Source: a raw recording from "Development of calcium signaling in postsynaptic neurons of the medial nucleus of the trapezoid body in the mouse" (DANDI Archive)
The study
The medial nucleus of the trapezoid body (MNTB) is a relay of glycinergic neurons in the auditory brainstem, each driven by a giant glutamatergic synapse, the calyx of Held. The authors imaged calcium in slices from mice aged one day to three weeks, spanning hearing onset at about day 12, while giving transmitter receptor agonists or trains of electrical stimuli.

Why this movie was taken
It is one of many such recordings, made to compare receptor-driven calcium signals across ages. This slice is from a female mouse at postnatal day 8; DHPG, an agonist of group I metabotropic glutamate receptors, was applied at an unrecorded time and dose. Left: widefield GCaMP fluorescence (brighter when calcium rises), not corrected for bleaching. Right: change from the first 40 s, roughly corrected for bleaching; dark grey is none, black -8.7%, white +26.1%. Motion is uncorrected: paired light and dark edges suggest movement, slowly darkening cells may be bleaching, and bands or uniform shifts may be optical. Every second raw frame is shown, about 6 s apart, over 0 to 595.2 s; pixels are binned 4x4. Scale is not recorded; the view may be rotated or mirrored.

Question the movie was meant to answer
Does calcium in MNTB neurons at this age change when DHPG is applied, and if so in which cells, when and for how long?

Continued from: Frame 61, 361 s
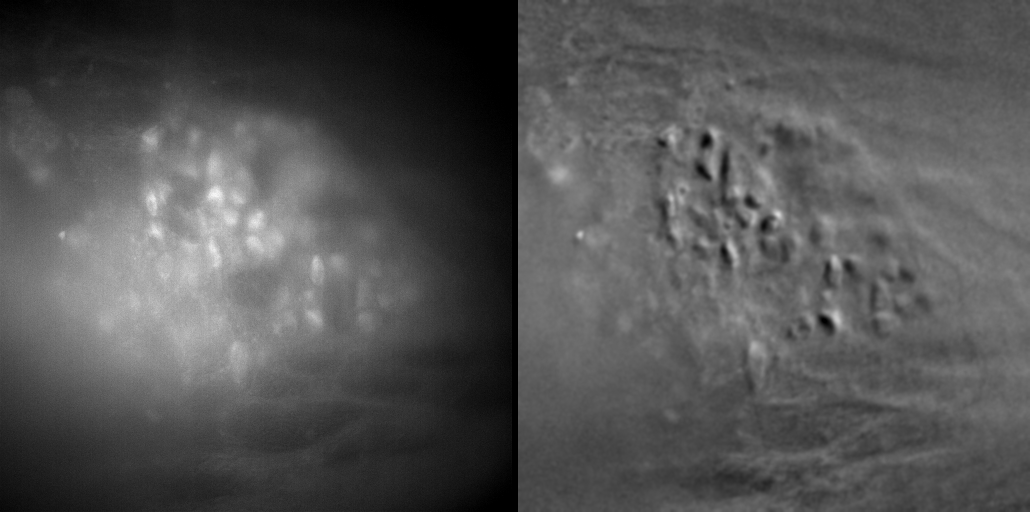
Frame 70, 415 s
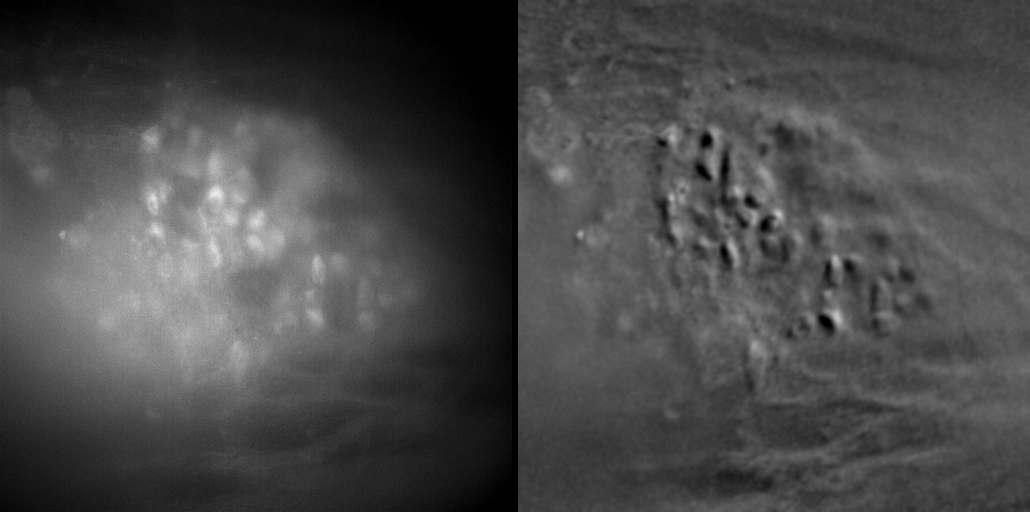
The MNTB neurons still show no calcium response of their own by 415 s. The added light fades slowly, from about 5% to 3% over the nucleus, with no recovery there; the swings in the faint tissue above and below are the marginal flicker. The somata keep the same light and dark sides, which deepen slightly as the slice goes on creeping, and none brightens as a whole cell.

The pale soma below the cluster now looks a little less distinct from its neighbours than at 361 s. A weak DHPG-driven calcium rise that is being cleared or desensitising could do this, but so could the cell leaving focus. Focus is the simpler reading, because other rounded outlines in the outlying tissue and the diffuse glow have become clearer over the same interval, while the small bright speck beside them has dimmed. The outlying patch itself stays light without clear gain, so the case for sustained signalling in either candidate is weaker, though not excluded.

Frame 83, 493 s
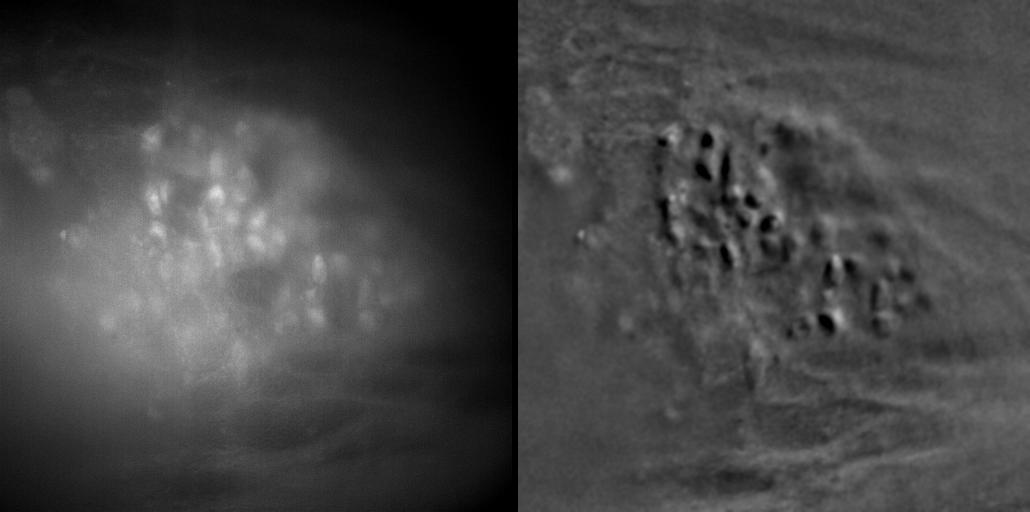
The MNTB neurons still show no calcium response of their own through 493 s: no soma brightens as a whole, and none flashes repeatedly, as cells with IP3-driven oscillations can. The last of the added light drains away, from about 3% to 1% over the nucleus. The slice keeps creeping at much the same pace, the dark sides of the somata deepen and many sharp somata go on losing contrast, so focus is changing as well as position.

The nucleus shows no shared elevation as the offset goes. That is weak evidence against a lasting rise, because the fading correction pulls each region toward baseline by the end of the recording. The pale soma below the cluster loses contrast and the outlying patch holds, while another rounded body in the diffuse glow becomes clearer. Opposite trends in different cells, with no common time, fit a moving focal plane better than one drug response.

If DHPG has reached these neurons, a quiet soma need not mean absent receptors. In other neurons, partly empty stores or low resting calcium can limit IP3-driven release without depolarisation, and that is a possibility here.

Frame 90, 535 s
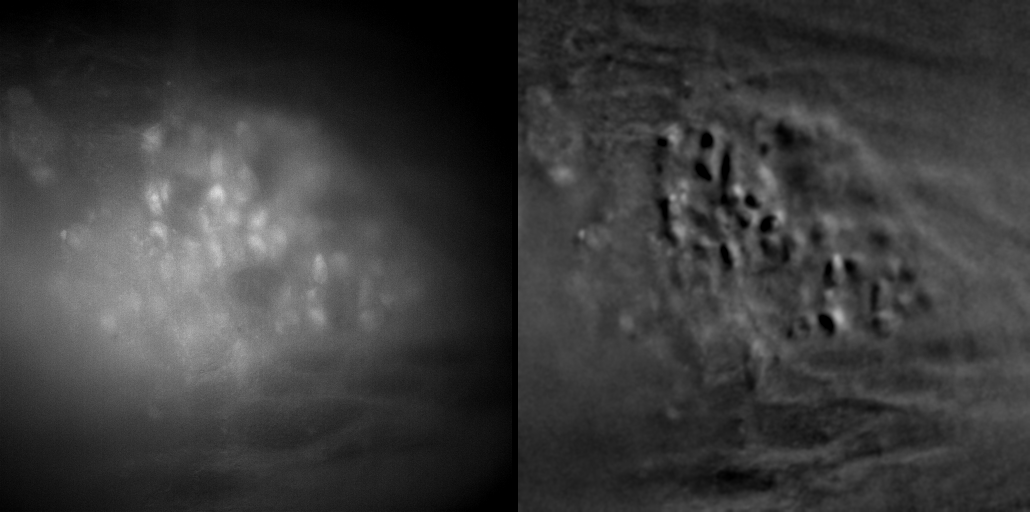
The MNTB neurons still show no calcium response of their own by 535 s. The nucleus drifts only from about 1% to baseline. The dips at 499 s and 535 s are largest above and below it, in the two marginal strips that have flickered together since before the lift, so they report neither late store release nor clearance of an earlier response. The nucleus stands out more at 535 s only because those strips fell. The dark sides of the somata go on deepening slightly as the slice creeps.

This keeps two optical effects apart: a brief flicker confined to the margins, which can take them below baseline, and the single long, even lift that has now gone from the nucleus.

A quiet soma would not rule out working receptors. At calyx synapses, postsynaptic metabotropic glutamate receptors can trigger endocannabinoid release that retrogradely suppresses transmission (earlier work cited in PMC7574661). Such signalling could be present here without a somatic calcium rise large enough to see, but this movie cannot test it.

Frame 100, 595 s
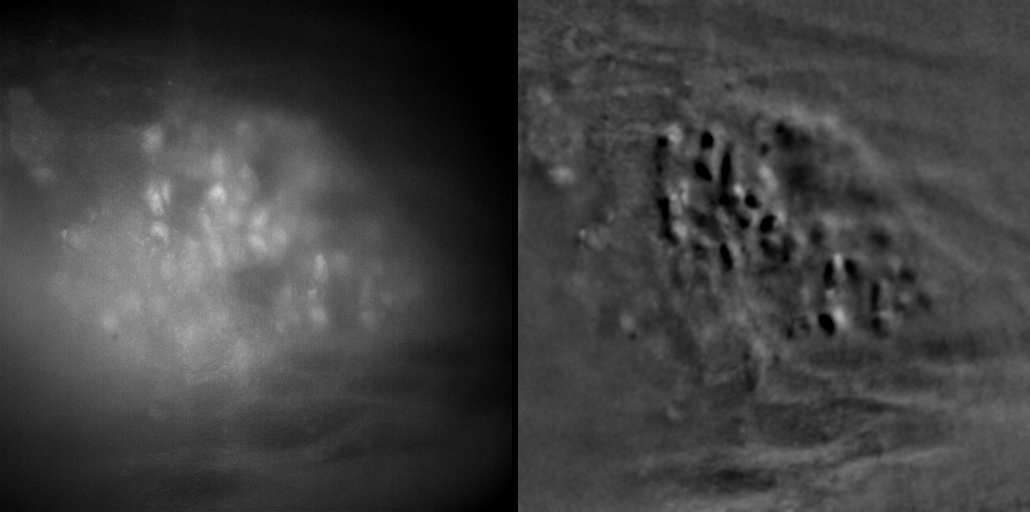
The MNTB neurons end the recording at 595 s without a convincing calcium response: no soma has brightened as a whole, and none has shown a rise and decay that would mark store release and clearance. The nucleus stays within about 1% of its corrected baseline, while the faint tissue above and below it dips at 541, 553 and 559 s with the marginal flicker. The slice is still creeping, so the somata's dark sides are deeper than before. The outlying patch holds its contrast, the pale soma below the cluster is near its starting contrast, and another rounded body in the glow is still becoming clearer, as cells crossing a moving focal plane would.

Strong, widespread DHPG-driven signalling in the visible cells is therefore unlikely within these ten minutes. A rise of about 3% of a soma's total signal over its surroundings, held through the period of added light, should have been visible in most cells. Weaker, very brief or slow rises, or one shared by cells and neuropil, could be lost to drift, 6 s sampling, the added light or the fading correction. Without a confirmed drug time and dose, or a stimulus here showing that these cells can respond, this silence cannot distinguish failed delivery, unresponsive cells, little group I receptor coupling to somatic calcium, or signalling that bypasses it.

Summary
MNTB principal neurons normally relay calyx of Held input as glycinergic inhibition. DHPG bypasses that fast synapse; in other neurons, group I receptors act through Gq and IP3 to release stored calcium.

At 0 s the neurons form two loose groups of GCaMP-bright somata. From about 54 s they develop paired light and dark edges, because the slice creeps slowly, and changes focus, for the rest of the recording. Between about 144 and 186 s the whole slice lightens; it then climbs slowly to about 16% over the nucleus near 306 s, begins to fall after 313 s, is halved by 337 s and drains to about 3% by 415 s. Bright and dim tissue gain almost the same absolute light, so this single long lift is probably not GCaMP reporting calcium. A separate flicker, confined to two strips at opposite margins, runs through the whole movie and makes the lift look as if it reverses every few seconds; over the nucleus it does not.

A pale soma below the cluster and an outlying patch become more distinct, but gradually and without following the lift, so refocusing is the likelier cause. No soma shows a convincing rise and decay.

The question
The movie answers this only partly. I saw no convincing DHPG-driven calcium rise in any identified MNTB neuron, so I can give neither a response onset nor a duration. The frames at 156, 253 and 361 s show this best: the light over the slice changes greatly while the somata keep displacement edges rather than brightening as whole cells. A soma-wide rise of about 3% of total signal over the surroundings, held through the lift, should have been visible in most cells.

The lift itself may show when the drug was there. Its fast start at about 150 s, plateau of some 165 s and fall from about 316 s look like solution arriving and washing out, and a recording of the same mouse given GABA and glycine shows the flicker but no such lift. A faintly fluorescent DHPG solution could cause it, but a change in bath or light path could too. If it does mark the drug, the neurons were exposed and stayed quiet at this resolution.

A strong, widespread response is unlikely. Weak, brief or few-cell responses remain possible, as does a small rise shared by cells and neuropil. With no recorded drug time, dose or positive control, the result does not show that P8 neurons lack group I receptor signalling.

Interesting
1. The slice-wide lift has the time course of a drug application but the spatial pattern of evenly added light. I am confident that it is mostly additive, and only moderately confident that it marks the drug. Averaging the field without checking this would give a false DHPG response of about 16%. Imaging the DHPG solution without tissue, or over a slice without GCaMP, would test this.

2. The neurons show no obvious spontaneous or synchronous transients. Loss of cochlear drive, or a poorly responsive slice, could explain this. I am fairly confident that events of a few percent lasting tens of seconds are absent from most visible cells, but 6 s sampling misses fast ones. Faster imaging, followed by glutamate or calyx stimulation, would test both explanations.

3. Rounded bodies well to the side of the cluster become clearer by 361 s and remain at 595 s. They could be neurons outside the main MNTB groups, or glia. The outlying patch gains contrast steadily from before the lift and keeps it after the lift has gone, so I am fairly sure the bodies are real and doubtful that they responded. Neuronal and astrocyte markers, motion-corrected volume imaging, and timed DHPG with and without mGluR1 and mGluR5 blockers would test this.

